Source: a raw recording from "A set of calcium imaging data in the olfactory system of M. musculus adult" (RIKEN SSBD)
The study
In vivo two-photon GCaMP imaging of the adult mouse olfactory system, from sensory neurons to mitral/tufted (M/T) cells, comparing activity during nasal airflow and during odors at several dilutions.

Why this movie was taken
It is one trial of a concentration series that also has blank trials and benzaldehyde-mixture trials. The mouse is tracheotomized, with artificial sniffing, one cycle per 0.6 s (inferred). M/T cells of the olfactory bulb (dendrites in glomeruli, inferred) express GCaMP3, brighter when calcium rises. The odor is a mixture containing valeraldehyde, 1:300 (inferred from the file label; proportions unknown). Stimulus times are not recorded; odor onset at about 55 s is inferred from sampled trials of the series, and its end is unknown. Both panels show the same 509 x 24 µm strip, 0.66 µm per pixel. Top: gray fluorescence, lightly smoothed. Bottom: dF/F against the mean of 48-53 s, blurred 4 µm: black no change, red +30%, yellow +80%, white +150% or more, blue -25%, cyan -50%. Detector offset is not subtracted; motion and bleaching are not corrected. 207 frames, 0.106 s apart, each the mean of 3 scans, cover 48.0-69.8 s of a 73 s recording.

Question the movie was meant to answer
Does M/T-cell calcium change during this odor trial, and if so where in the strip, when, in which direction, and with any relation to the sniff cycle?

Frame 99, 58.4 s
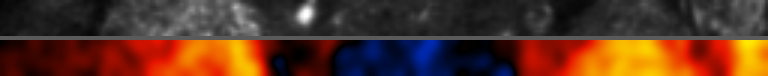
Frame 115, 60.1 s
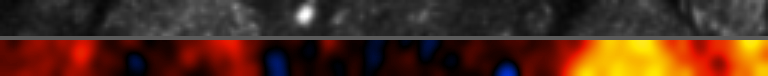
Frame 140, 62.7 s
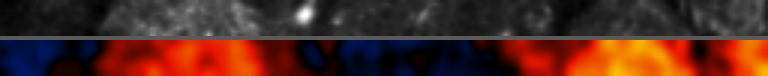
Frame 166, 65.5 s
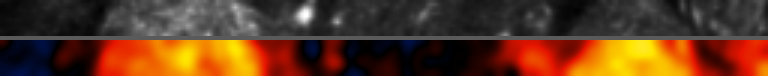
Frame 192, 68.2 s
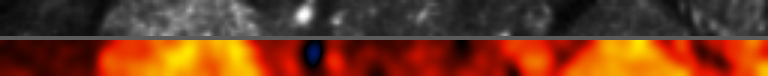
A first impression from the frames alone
The tuft's beat within the sniff moves earlier during odor while its mean calcium is falling. Measured in the notes: the tuft peaks about 0.04 s after the mid-strip before odor, about 0.13 s before it during late odor, and almost with it afterward. Timing therefore shifts even as the mean level collapses. It is known that stronger sensory drive shortens response latency within a sniff. Inference: phase may keep reporting odor after the amplitude signal has adapted. The shift is only one to two frames, and summing a falling baseline with a changed waveform can also move a peak.

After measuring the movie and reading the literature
Odor shifts the beat's timing as brightness fades
In one patch of one mouse's olfactory bulb, the small calcium beat that follows each artificial sniff came earlier during odor in all four odor trials and not clearly in the single blank, and in the two trials where brightness sank most of the way back to rest the beat still stayed early; it returned only partly afterward in the main trial.

What cannot be tested comes first: odor times and airflow are not recorded, each condition has one trial, and all come from one field of one mouse.

Every territory brightens and dims once per artificial sniff, at 1.668 Hz in all five movies. The broad tuft, probably one glomerulus, peaks 43±7 ms after the mid-strip before odor and 131±12 ms before it in late odor. The change is -173 ms, 95% CI -194 to -146, and the same against the left region. The first reader's numbers stand.

It occurs in 4 of 4 odor trials (-173, -135, -93, -87 ms) and not clearly in 1 of 1 blank (-16, CI -37 to +9). Against the left region the shifts at 1:2700 and 1:8100 shrink to -53 and -46, and the weakest overlaps the blank. The blank is informative because its tuft also brightens and its beat grows, for an unknown reason.

The processing did not make it. A falling baseline would give +23±9 ms. Averaging three scans preserves timing, and subtracting mid-strip light enlarges the shift. Lateral motion does not change with odor; depth motion is untested.

The title needs correcting. The beat does not keep moving earlier as the mean falls: it is -126, -128, -138 ms while the mean drops from +1.01 to +0.19. A nearly returned mean with an early beat is seen in 2 of 4 odor trials; mean and beat size both near rest in 1 of 4. In the other two the mean stays high and the beat is early anyway, so a falling mean is not required.

After odor the beat moves later in 4 of 4 trials (53-98 ms), even where the mean rebounds. Recovery is incomplete: 75 ms remains in the main movie, 37 ms in the last seconds. The blank, however, drifts -43 ms by then, so residuals of that size mean little.

That odor changes the tuft's phase is seen. That phase 'reports' odor, that the mean 'adapted' rather than was suppressed, and that stronger drive shortens latency are untested; dilution order is lost on a fixed clock. An unchanged airflow rhythm plus an earlier odor rhythm would also fit.

Nearest opened work: putative mitral cells fire earlier during excitatory odor responses (PMC7378796); repeated sniffing slightly delays M/T responses (PMC4672005), too little to detect here. The likely source, Iwata et al. 2017, has phase coding of odor in its title. As I recall, unverified, its abstract calls phase shifts stable across sniffs and rate labile. I could not open it. The finding is real but probably the dataset's own message.

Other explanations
1. Falling baseline: rejected, simulation +23±9 ms against -131. 0.02.
2. Frame averaging (3 scans): rejected; simulated 170 ms shifts come back as -169 to -170 and no shift as 0 to 6 ms. 0.01.
3. Out-of-focus mid-strip light mixed into the tuft: cannot create it; subtracting 20-60% of mid-strip light leaves late odor at -149 to -183 ms and makes the shift larger. It may mask, and it also makes pre-odor lags less certain. 0.02.
4. Superposition of an unchanged airflow rhythm and an earlier odor rhythm: not excluded. Against one fixed component: difference-phasor timing varies, -180, -129, -73, -81 ms. About 0.4 within the best explanation.
5. Indicator kinetics or saturation: a one-stage low-pass filter allows at most 90 degrees (150 ms) and late mean is near rest (inference). 0.05.
6. Motion: apparent displacement at sniff frequency below 0.1 displayed pixel along x and y, before and during odor alike; depth motion untested. 0.03.
7. Slow drift without odor: the blank moves -43 ms late in the trial. Too small for the main shift, but could explain much of the residual after odor and weakens the 1:8100 case.
8. Stronger drive, shorter latency: benzaldehyde shifts order with dilution against mid-strip (-135, -93, -87) and left region (-113, -53, -46), but not against the clock (about -112, -65, -106). Undecided.

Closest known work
Nearest paper opened: PMC7378796: putative mitral cells fire earlier in the sniff during excitatory odor responses (206.7 vs 268.6 ms, anesthetized); putative tufted cells do not. Same direction; there graded with firing rate in single cells. Left over here: the early phase in the dendritic signal persists while the mean falls (2 of 4 trials).
PMC4672005 (opened; awake M/T spikes): repeated sniffing lowers excitatory amplitude and DELAYS responses (median 4.1 ms; 15.3 ms for sharp ones, sniff 7 vs 1). Here no return of timing is seen as the mean falls, but such small delays would be missed.
Likely source, Iwata et al. 2017 (no PMC id found, not opened; title verified, abstract from memory): probably contains the main claim, so little or nothing is left as new.
PMC8059884 (opened): variable adaptation of glomerular glutamate input, weaker inhalation coupling at higher concentration; not this comparison in the passages read.
PMC12236928 (opened): earliest-activated glomeruli and MTCs report identity across concentration.
PMC8369031 (opened), PMC10957668 (opened), PMC6325545 (opened): nothing on this in the passages read. PMC8422849 (opened): no match for Iwata.
PMC4585128, PMC5179112, PMC3610170: abstracts only.

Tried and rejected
Rejected as causes: trend, 3-scan averaging and mid-strip contamination, lateral motion.
Measurements against my reading: incomplete recovery after odor in 3 of 4 odor trials against mid-strip (-75, -38, -34 ms; 1:2700 -10, CI including 0), and 2 of 4 against the left region (-70, -32); blank drifts -43 ms by 66.5-69.9 s; smaller shifts with the left reference (1:8100 overlaps the blank); mid-strip moves up to 28 ms; left region moves -59 ms on the clock at 1:8100 (all). Beat size stays 2-4 times rest in 3 of 4 odor trials, and mean stays high in 2 of 4, so 'amplitude has adapted' fits only the main movie fully. Dose order is lost on the clock.
Early window (55.6-58 s) in the main movie is -90±37 ms, too uncertain to date the onset within it. Sliding phase swings where windows straddle onset or offset and was not used. Folding shows the whole waveform earlier, but the 1:300 fold is noisy. Scripts in checks failed or returned nothing and were rerun.

